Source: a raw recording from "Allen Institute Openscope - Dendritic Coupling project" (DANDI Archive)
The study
Awake head-fixed mice, free to run on a wheel, watch Gabor-patch sequences and natural movies while a dual-beam two-photon mesoscope records two depths of a visual cortical area at once. The project asks whether coupling between apical dendrites and cell bodies depends on how well visual input matches predictions.

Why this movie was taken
It is one recording of many, not chosen for its content, and may be uneventful. Male mouse 634402 (Cux2-CreERT2;Camk2a-tTA;Ai93, 133 days), anteromedial visual area. GCaMP6f in layer 2/3 pyramidal neurons brightens when calcium rises with activity. Left: nominal 50 µm, aimed at apical dendrites (may include upper somata). Right: nominal 178 µm, aimed at cell bodies. A bright cell can ghost at the same spot in the other panel. Movies, all forward: 'Touch of Evil' 0.8-9.8 and 10.8-19.8 s, 'worms' 20.8-29.8 s, 'flower' 30.8-39.8 s, 'Touch of Evil' from 40.8 s; blank screen between. Running speed is 0 throughout. 160 frames over 42.55 s, each averaging 3 raw frames (11.2 Hz), so fast transients are blurred. Motion-corrected and denoised by the authors; fixed contrast set separately per panel, gamma 0.7. No scale; orientation may be rotated or mirrored.

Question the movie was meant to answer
Which structures in each plane change brightness, when relative to the movies and blanks, and do changes in the two planes coincide?

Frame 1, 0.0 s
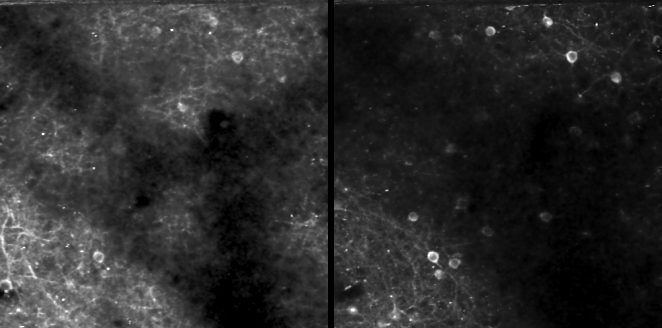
The system is a local population of layer 2/3 pyramidal neurons in the anteromedial visual area of an awake, stationary mouse. Each cell body integrates input from its basal dendrites and from an apical dendrite that climbs toward the surface, where, in other work, tufts receive much long-range feedback. Spikes open voltage-gated calcium channels in the soma and can back-propagate into the dendrites, while dendritic inputs can also raise calcium locally. GCaMP6f reports both, rising quickly and decaying over hundreds of milliseconds. The two planes test whether these compartments act together as movies start and stop.

The deeper plane holds scattered somata, many of them rings because the sensor is largely excluded from the nucleus; the brightest sends out thin dendrites. The shallow plane is mostly a mesh of fine dendrites, with thicker branches in one corner. Several of its rings match deeper somata position for position, so they are probably ghosts, whereas the bright body amid radiating branches has no deep partner and may be a real upper cell. The dark bands are probably shadows of surface vessels, limiting what can be read beneath them.

The screen is still blank. One frame cannot separate activity from sensor expression, so these brightnesses are only a starting reference.

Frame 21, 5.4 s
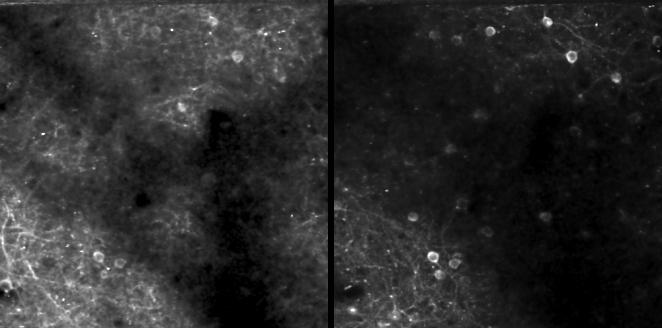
Activity under the first movie is sparse and asynchronous: individual neurons and short dendritic stretches change at different times, with no shared response at movie onset. In the deep plane, the uppermost bright soma saturates at 4.0-4.3 s with its long dendrites lit, fades by 4.5 s and is back near baseline by 5.4 s, consistent with a brief spike burst that back-propagates. Its shallow counterpart brightens in step at the same position with about a quarter of the deep rise, so it is probably a ghost. Earlier, at 3.2-3.5 s, one of two touching deep somata in the lower cluster flashes briefly, with a patch of deep dendrites below the cluster.

A shallow ring over the other soma of that pair emerges by 3.5 s and persists while the deep soma fades, so crosstalk alone does not explain it; slight focal drift could contribute. By contrast, several separate shallow spots and stretches light together, peaking at 4.8 s, with almost no change beneath them: probably real dendritic calcium, perhaps in one tree whose soma lies out of plane.

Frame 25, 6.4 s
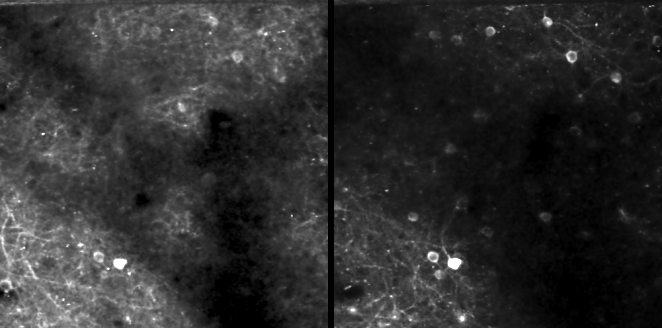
One layer 2/3 neuron in the lower cluster has probably just fired a strong burst, midway through the first movie and with no stimulus transition to trigger it. Its deep soma is still a dim ring at 5.9 s, brightens at 6.2 s and saturates the display by 6.4 s, so calcium is still building as spikes accumulate. A thin process reaching away from it also brightens by 6.4 s, suggesting calcium entry into a dendrite, probably through back-propagating spikes. The same-shaped shallow body brightens in step at the same position, so it is most likely a ghost.

The neighbouring deep somata stay nearly level, so the cluster is not acting as one. A short, compact deep process near the far margin flares in step with the burst and has its own faint shallow copy.

In the shallow plane, a beaded dendritic stretch is clear at 5.6-5.9 s and fades by 6.4 s, before the burst peaks; a deep dendrite in the same region lights at the same time. Shallow spots beside the cluster brighten alongside the burst, making them candidates for real coupling, but nothing traces them to this soma.

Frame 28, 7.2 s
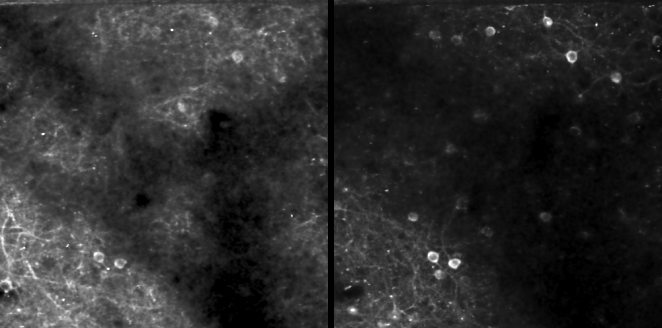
The neuron that burst is now clearing its calcium, probably because its firing has slowed or stopped while pumps and exchangers remove the load, although the first movie is still running. Its deep soma remains saturated at 6.7 s, starts to fall by 7.0 s and is a bright ring again at 7.2 s, still above its dim pre-burst level. Saturation hides the true peak, so GCaMP6f's decay cannot be timed precisely. The thin process reaching away from the soma fades over the same interval, supporting a shared event in soma and dendrite. The matching shallow body falls in step, as a ghost would.

Shallow puncta beside the cluster, including the one that brightened with the burst, are much dimmer by 6.7 s and largely gone by 7.0 s. Small dendritic compartments generally clear calcium faster than somata, but a shared decline does not prove they belong to this cell. The deep process near the far margin also fades, while neighbouring somata stay nearly steady, so activity remains sparse.

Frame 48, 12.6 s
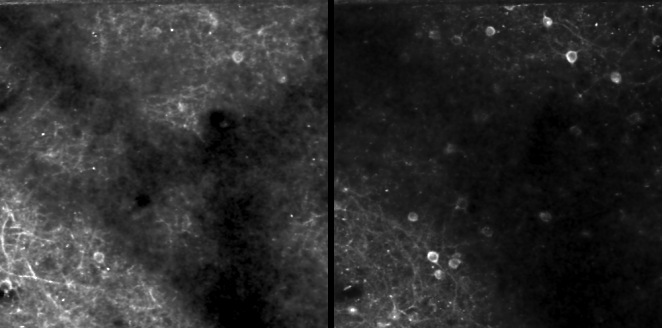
The bursting neuron first clears its calcium and then refills it towards the end of the first movie. Its deep soma reaches a low point near 8.3 s, climbs steadily from about 8.6 s to a peak at 9.9 s and is a dim ring again by 10.7 s. Because the climb begins more than a second before the movie ends at 9.8 s, it is not a simple offset response; growing spike firing during the last second of the movie is more likely. The brightest soma of the same cluster climbs over the same interval and peaks at 9.6 s, so the two cells may share input or a change of internal state. The matching shallow body brightens weakly at 9.6-9.9 s, then fades and is nearly gone by 12.6 s, as a faint ghost would.

Most other deep somata stay steady, so the second movie evokes no visible shared response by 12.6 s. In the shallow plane, the suspected upper soma loses its rounded body as surrounding dendrites sharpen, and a spot appears inside the neighbouring dark hole. Together these suggest slight focal drift rather than dendritic activity.

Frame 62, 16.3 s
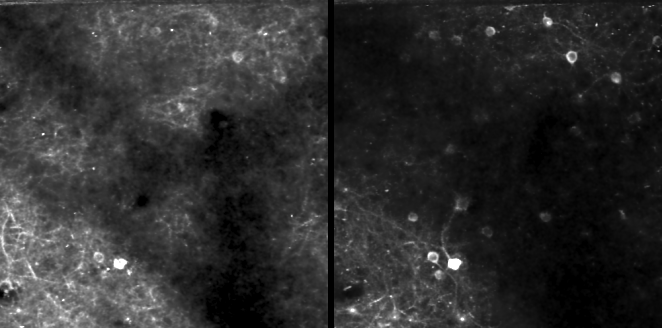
The neuron that burst during the first movie has fired strongly again, with somewhat clearer dendritic involvement. Its deep soma is still a dim ring at 15.8 s, rises at 16.1 s and saturates by 16.3 s, while the process that also lit in the first burst brightens more, running to a fuzzy structure that brightens too. Back-propagating spikes probably carry calcium into this branch, though the fuzzy structure could be a branch point or another cell. The short deep process near the far margin flares with the soma for the second time, so it may belong to the same neuron.

The timing suggests a trigger after all: both bursts begin 5.3 s after 'Touch of Evil' began. Shallow spots far from this cell, at the opposite side of the field, peak at 16.1 s; the same group lit at 4.8 s and again, more weakly, at 6.4 s. If the clip repeats identically, several structures may prefer one scene, although two events could coincide by chance.

The shallow body saturates at the matching position, as a ghost would. A small shallow spot beside it also brightens strongly while the deep plane at that spot hardly changes, keeping it a coupling candidate. Most other somata stay steady.

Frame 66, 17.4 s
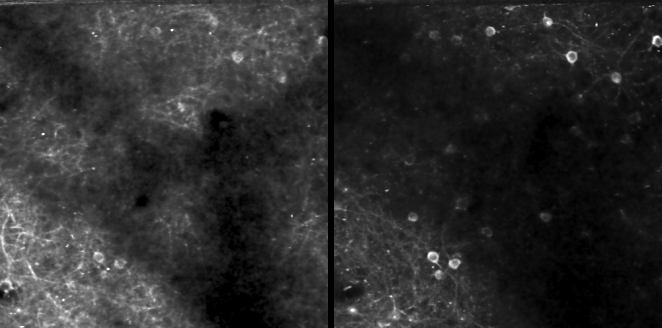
Activity passes from one layer 2/3 neuron to another while the second movie still runs. The bursting neuron clears its calcium, probably because its firing has slowed: its deep soma stays saturated through 16.9 s, is a bright ring at 17.1 s and dimmer by 17.4 s. Its process toward the fuzzy structure, and that structure itself, are already fading at 16.6 s and faint by 16.9 s. Thin dendrites have more membrane per volume, so pumps probably empty them sooner, although saturation hides the soma's early decline.

A deep soma at the far upper margin begins to brighten at 16.6 s and peaks at 17.4 s, a separate spike burst. The thin processes between it and a nearby soma change very little, so no dendritic calcium entry can be claimed for this cell.

The shallow body fades with its deep match, as a ghost would. The adjacent shallow spot weakens earlier, like the deep process, so coupling remains possible but untraced.

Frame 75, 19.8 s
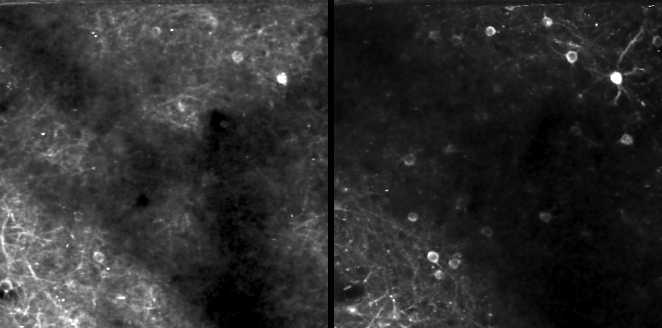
The local network moves from one fading cell to a near-simultaneous burst of activity in several, just as the second movie ends. The soma at the upper margin clears its calcium with a second, smaller rise at 18.5 s and is faint by 19.8 s, while the twice-bursting neuron settles to a dim ring.

A nearby deep soma, steady through 19.3 s, then saturates by 19.8 s with several radiating branches lit, including one that passes beside a ring-shaped neighbour. This probably reflects a strong spike burst back-propagating into its dendrites. The matching shallow body saturates and the brightest deep branches leave faint shallow copies, probably ghosts; no other shallow stretch around it lights clearly, so the burst shows little sign of reaching the upper plane here.

A second deep soma below it, a fainter distant one and dendrites in the far lower corner also brighten, the corner in both planes at once, with a separate bright shallow streak nearby. A deep soma near the upper margin had already peaked at 19.5 s, and the corner dendrites were rising then. Activity therefore began before the 19.8 s offset, so a late-scene response or shared arousal fits better than an offset response.

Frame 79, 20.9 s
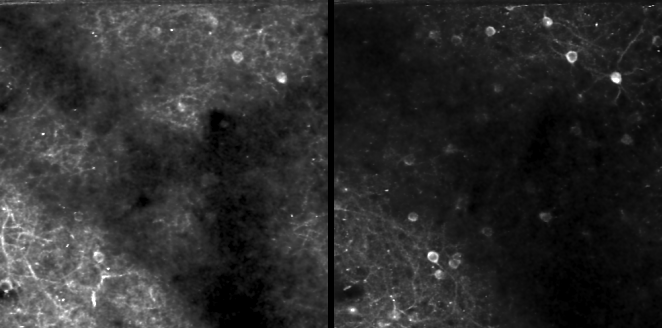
The near-simultaneous activity ends during the blank, and a separate dendritic event then begins in the shallow plane. The strongly bursting deep neuron clears its calcium: its branches fade steadily while its soma stays saturated to about 20.3 s, then falls to a still-bright body by 20.9 s. The matching shallow body declines with it, as a ghost would. The deep soma below it dims, the fainter distant one peaks near 20.1 s, and the lower-corner dendrites and the shallow streak fade within half a second, so these responses were brief.

In the shallow plane, a forked dendrite beside the lower cluster starts brightening by 20.6 s and is strong along its branches by 20.9 s. No deep structure brightens with it, so this is probably real dendritic calcium. Its fork overlies a deep soma that stays steady, but parentage is untraced; local dendritic input or spikes in an out-of-plane parent cell could both explain it. Its rise seems to precede 'worms' at 20.8 s, arguing against a simple onset response.

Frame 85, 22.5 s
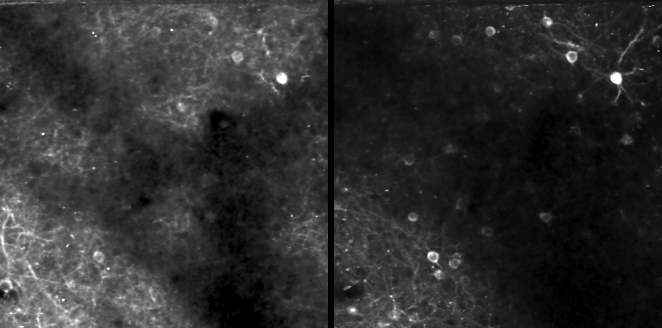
The deep neuron that burst near the end of the second movie has fired strongly again about 1.7 s into 'worms', now with the best candidate so far for soma-dendrite coupling. Its calcium keeps falling until about 21.9 s; then between 22.2 and 22.5 s its soma saturates and its radiating branches light up, as expected if spikes back-propagate through them. In the same frame, shallow dendritic stretches brighten on the near side of its matching position and further toward the upper margin. They lack equally bright deep counterparts, so they are probably real dendritic calcium rather than ghosts like the shallow body. They could be this cell's apical branches, but no visible path connects them. At 19.8 s the deep branches were just as bright without these stretches lighting, so spread to the upper plane seems to vary; in slices, back-propagating spikes invade layer 2/3 branches unequally (PMC8979587).

A deep dendrite beside the neighbouring ring-shaped soma also brightens while that soma stays steady, as it did at 19.8 s, so it probably belongs to the bursting cell. Shallow dendrites in the far lower corner brighten at 22.2-22.5 s too, so this cell is not alone in its timing. The forked shallow dendrite clears by about 21.7 s without its underlying soma changing, supporting a brief dendritic event.

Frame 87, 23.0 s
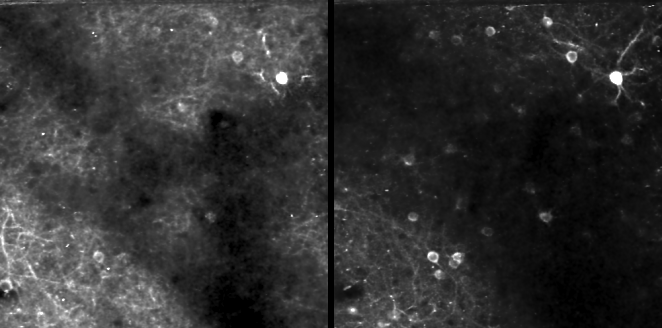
The bursting neuron's calcium event now peaks in dendrites, strengthening the case for soma-dendrite coupling. Around its matching position, several separate shallow stretches brighten together at 22.7 s and dim together by 23.0 s, as branches of one apical tree cut by the plane might. Back-propagating spikes could invade them all, although synchronous synaptic drive or another parent cell remains possible. The stretch toward the near margin runs beside a deep branch rather than over it and brightens far more than the faint copies cast by other deep branches, so crosstalk explains little of it. The deep soma stays saturated, so its own peak is hidden. The deep dendrite beside the neighbouring ring also brightens and then weakens, supporting its link to this burst rather than to that steady ring.

By 23.0 s, about 2.2 s into 'worms', other deep neurons join: the upper of the two touching cells in the lower cluster, which also flashed at 3.2-3.5 s, brightens with the same deep dendrite patch below it, as do two separate somata, while a faint one below the bursting cell fades. A faint shallow ring appears at the matching position of one, probably as a ghost. Most cells remain steady, so recruitment is still sparse.

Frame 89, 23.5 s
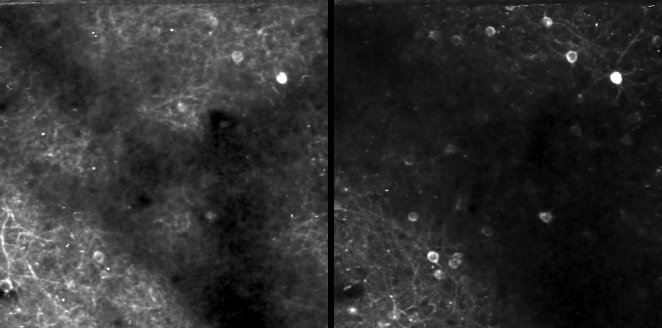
The bursting neuron and its candidate dendrites are now clearing calcium, probably because its firing has slowed or stopped about 2.5 s into 'worms'. The separate shallow stretches around its matching position weaken together by 23.3 s and leave only faint traces by 23.5 s. Its deep branches, and the dendrite beside the neighbouring ring-shaped soma, fade over the same interval. This shared decline fits one cell's tree, but adds little to the earlier shared rise, since thin dendrites of different cells could clear at similar rates. The deep soma is still partly saturated, but its saturated core shrinks from 23.3 s, so its calcium is falling too, apparently later than in the branches.

The recruitment seen at 23.0 s is brief: the lower-cluster neuron and one separate soma dim by 23.5 s. The other recruited soma peaks at 23.3 s and is already weaker at 23.5 s, together with the faint shallow ring at its position, as a ghost would. Most remaining cells hold steady, so 'worms' has not produced a sustained population response.

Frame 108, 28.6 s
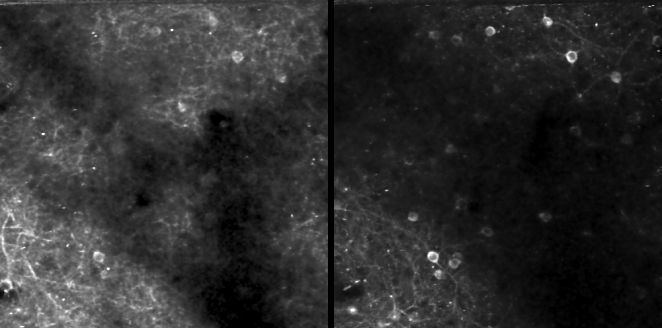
The local network settles into near-quiet through the middle of 'worms', as the bursting neuron finishes clearing its calcium and no comparable burst replaces it. Its deep soma drops out of saturation by 24.4 s, falls further by 25.2 s and then holds nearly level. This fast-then-flat course suggests that firing has stopped or become too sparse to show, while pumps and exchangers restore resting calcium. Its matching shallow body falls in step, as a ghost would, and the surrounding candidate apical stretches do not relight, so the coupling case gains no new evidence.

The remaining recruited deep soma is back near its resting level by about 24 s, and the faint shallow ring at its position disappears with it. One soma near the upper margin brightens at 27.6-27.8 s and is dimmer by 28.6 s, probably a small spike burst. Most other somata and the dendritic mesh stay steady, so continued movie input alone is not driving the visible population strongly.

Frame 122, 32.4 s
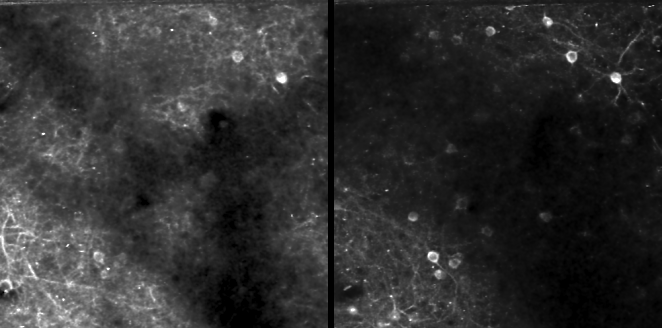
The neuron whose firing straddled the previous movie change now repeats that pattern. Its deep soma is dim at 29.2 s, rises in the frame that spans the 29.8 s end of 'worms', peaks at 30.0 s, is a ring again by 31.0 s, then refills at 32.4 s, about 1.6 s into 'flower'. Earlier it burst at 19.8 and 22.5 s, so this cell may signal movie changes or shifts in internal state. The dark rim at 31.8 s is probably a processing artefact.

The ring-shaped neighbour fires between these two events: its deep soma jumps at 31.6 s, 0.8 s into 'flower', and is settling by 32.1 s, with a shallow ghost and no change in the bursting cell's branches. The two neighbours are therefore active at different moments.

The second burst lights the radiating branches and again the dendrite beside the ring, supporting its link to the bursting cell. Shallow stretches around the matching position are only beginning to brighten at 32.4 s, while shallow dendrites in the far lower corner brighten again. At 30.0-30.5 s the deep branches lit faintly and the stretches hardly changed, so spread into the upper plane may depend on burst strength.

A faint deep soma below brightens at 29.7-30.2 s with no shallow copy at all.

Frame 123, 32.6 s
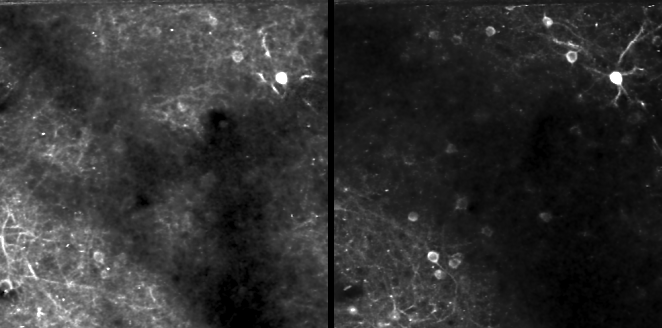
The burst in the neuron that fires around movie changes is still building 1.8 s into 'flower', and calcium now floods its dendritic tree. Its deep soma fully saturates and its radiating branches brighten, as does the dendrite beside the neighbouring ring-shaped soma. That ring, already settled after its own event at 31.6 s, stays level, which again argues against it being the parent.

In the shallow plane, at least four separate stretches around the matching position intensify together, including the one toward the upper margin. This resembles the pattern at 22.7 s, as expected if the plane cuts the same apical tree. The brightest deep branch leaves only a faint shallow copy, so crosstalk alone cannot explain these much brighter stretches. Back-propagating spikes are the simplest cause, but dendritic spikes or shared input could contribute, and parentage is still untraced. The stretches were weak at 32.4 s and strong a frame later, so they can lag the first somatic rise; but at 30.0 s no such rise followed in the next frames, so that smaller burst probably did not spread as far.

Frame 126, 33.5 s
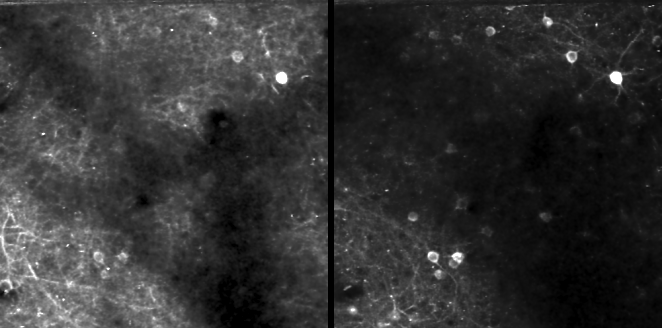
The neuron that fires around movie changes passes its dendritic calcium peak and starts to clear, while a lower-cluster cell becomes active. The four or so shallow stretches around its matching position are brightest at 32.9 s, together with its deep branches, then all weaken by 33.2 s and further by 33.5 s. This repeated rise and fall makes one tree more plausible, but parentage remains untraced. The deep soma stays saturated, so slower clearance or continued firing would look alike. The dendrite beside the ring-shaped soma also fades while that ring stays level, again arguing against it as the parent.

Dendritic calcium peaked about 2.1 s into 'flower' and 1.9 s into 'worms'. This cell showed no burst after either 'Touch of Evil' onset, so a generic onset response is doubtful.

The upper of the two touching cells in the lower cluster brightens by 33.2 s and more by 33.5 s, probably from a separate spike burst, about half a second after a deep dendrite patch below it peaked at 32.9 s. The same pair lit at 3.2-3.5 s and 23.0 s, so it has now been active 2.2-2.7 s into three different movies. Its shallow match emerges in step, probably as a ghost.

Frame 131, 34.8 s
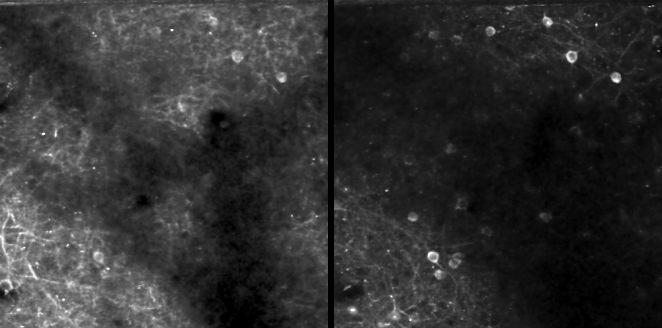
The neuron that fires around movie changes is clearing its somatic calcium about 3-4 s into 'flower', probably because its burst has ended. Its deep soma is still largely saturated at 33.7 s, dims clearly from about 34.0 s and is a moderately bright body by 34.8 s, well after its branches began fading. This lag fits slower clearance from the larger soma, although saturation hides when its decline began. The shallow body falls in step, as a ghost would. The stretch toward the upper margin fades early, while one beside the matching position remains faintly visible and may partly be resting fluorescence.

The lower-cluster neuron dims sharply by 33.7 s, and its shallow match soon disappears, so its event was brief. A deep soma just above the cluster then flashes at 34.3 s and is nearly back to rest by 34.8 s, another isolated small burst. The ring-shaped soma holds nearly level, drifting slightly down. A few short shallow stretches on the opposite side brighten at 34.3-34.5 s without an obvious deep match, possibly local dendritic calcium.

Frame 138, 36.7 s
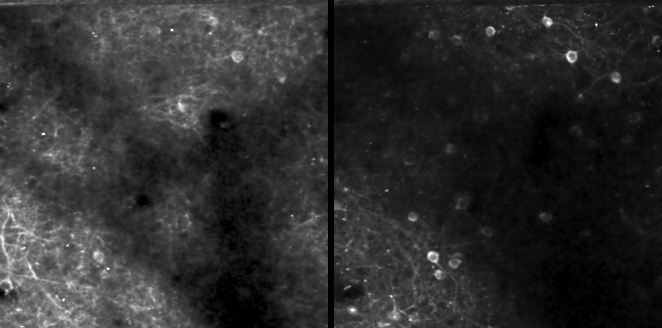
Shallow dendrites now show brief, separate calcium events while the deep plane fires only small, scattered ones through mid-'flower'. The short stretch that lit by 34.5 s has already weakened by 35.1 s. A small forked dendrite close by then brightens by 35.9 s, is fading by 36.1 s and merges back into the mesh by 36.4 s. The first stretch does not relight with it, so a single spike invading both as branches of one tree is unlikely. Nothing at the matching deep position brightens, making a ghost unlikely. Local synaptic input or a dendritic spike could cause these events, but spikes in a parent cell outside the imaged volume would look the same.

In the deep plane, dendrites in the lower corner light briefly at 35.3 s, a soma near the upper margin brightens modestly at 35.3-35.6 s and a fainter neighbour at 36.1 s, each alone. The neuron that fires around movie changes keeps clearing calcium: its soma falls to a modest level by about 36 s, its radiating branches fade, and the shallow body becomes faint in step, as a ghost would. Its ring-shaped neighbour declines only slightly.

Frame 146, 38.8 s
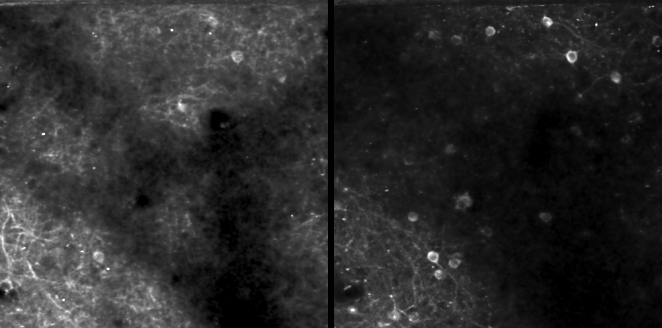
One deep structure above the lower cluster becomes active late in 'flower', while the rest of the visible population stays nearly steady. It is only a dim patch until 37.7 s, brightens by 38.0 s, peaks near 38.5 s, about 7.7 s into the movie, and is already weaker by 38.8 s. This brief calcium rise fits a small spike burst, but the ragged outline makes its identity uncertain: it could be a cell body with lit proximal dendrites, or a dense dendritic branch point whose soma lies out of plane. It is the fuzzy structure that brightened modestly at 16.3 s when the lower-cluster neuron burst; now it is far brighter while that neuron stays at rest, so it can act alone and is probably a separate cell. No matching shallow body emerges beside the dark hole at that position, but weak deep events sometimes leave no visible ghost, and no shallow dendrite nearby lights with it.

In the shallow plane, the mesh dims modestly around the earlier dendritic events, including a thin straight stretch. Calcium clearance would do this, but slight focal drift could contribute. The neuron that fires around movie changes has not visibly fired again.

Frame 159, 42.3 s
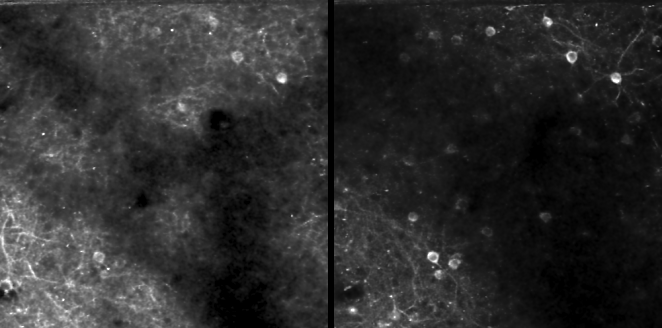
The neuron that fires around movie changes becomes weakly active again as 'flower' gives way to the third 'Touch of Evil'. Its soma rises slightly at 39.6-39.9 s, around the offset, much less than at the two previous movie ends. Its deep branches are faintly visible by 40.7 s, just before the new movie, and at 42.3 s, 1.5 s into it, soma and branches are clearly bright. Dark rims at 41.2-41.7 s, probably processing artefacts, prevent reading whether somatic calcium fell between two bursts.

A burst now follows a 'Touch of Evil' onset, unlike the first two, so clip identity alone does not decide whether this cell fires; recent history or arousal may matter. Shallow dendrites in the far lower corner also brighten at 42.3 s, as they did around 22.5 and 32.4 s, so the timing is shared by at least one other structure.

The shallow stretches around the ghost-like body are visible but have barely brightened at 42.3 s, although the deep branches are already lit; the same lag appeared at 32.4 s. The ragged deep structure fades by 39.9 s, confirming a brief event.

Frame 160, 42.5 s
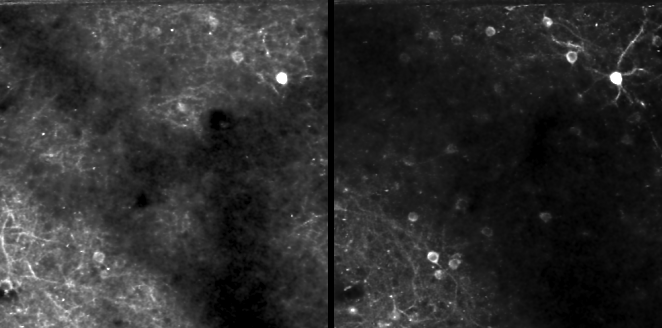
The neuron that fires around movie changes is in a full burst as the recording ends, 1.7 s into the third 'Touch of Evil', and calcium is rising through its dendrites. Between 42.3 and 42.5 s its deep soma goes from bright to saturated and its radiating branches intensify. The dendrite beside the ring-shaped soma brightens too, while that ring stays level, again pointing to the bursting cell as the likelier parent. Back-propagating spikes are the simplest explanation.

The shallow stretches around the matching position, including the one toward the upper margin, now brighten in step. They have no equally bright deep copies, and the strongest deep branch leaves only a faint shallow one, so crosstalk alone is unlikely. This third recurrence strengthens the coupling case, though no path is traced; the shallow body saturates as a ghost would.

Bursts at about 1.7 s into three successive, different movies suggest onset-linked timing rather than scene preference, although the first two onsets evoked none. Other cells stay nearly steady, and the peak falls beyond the recording.

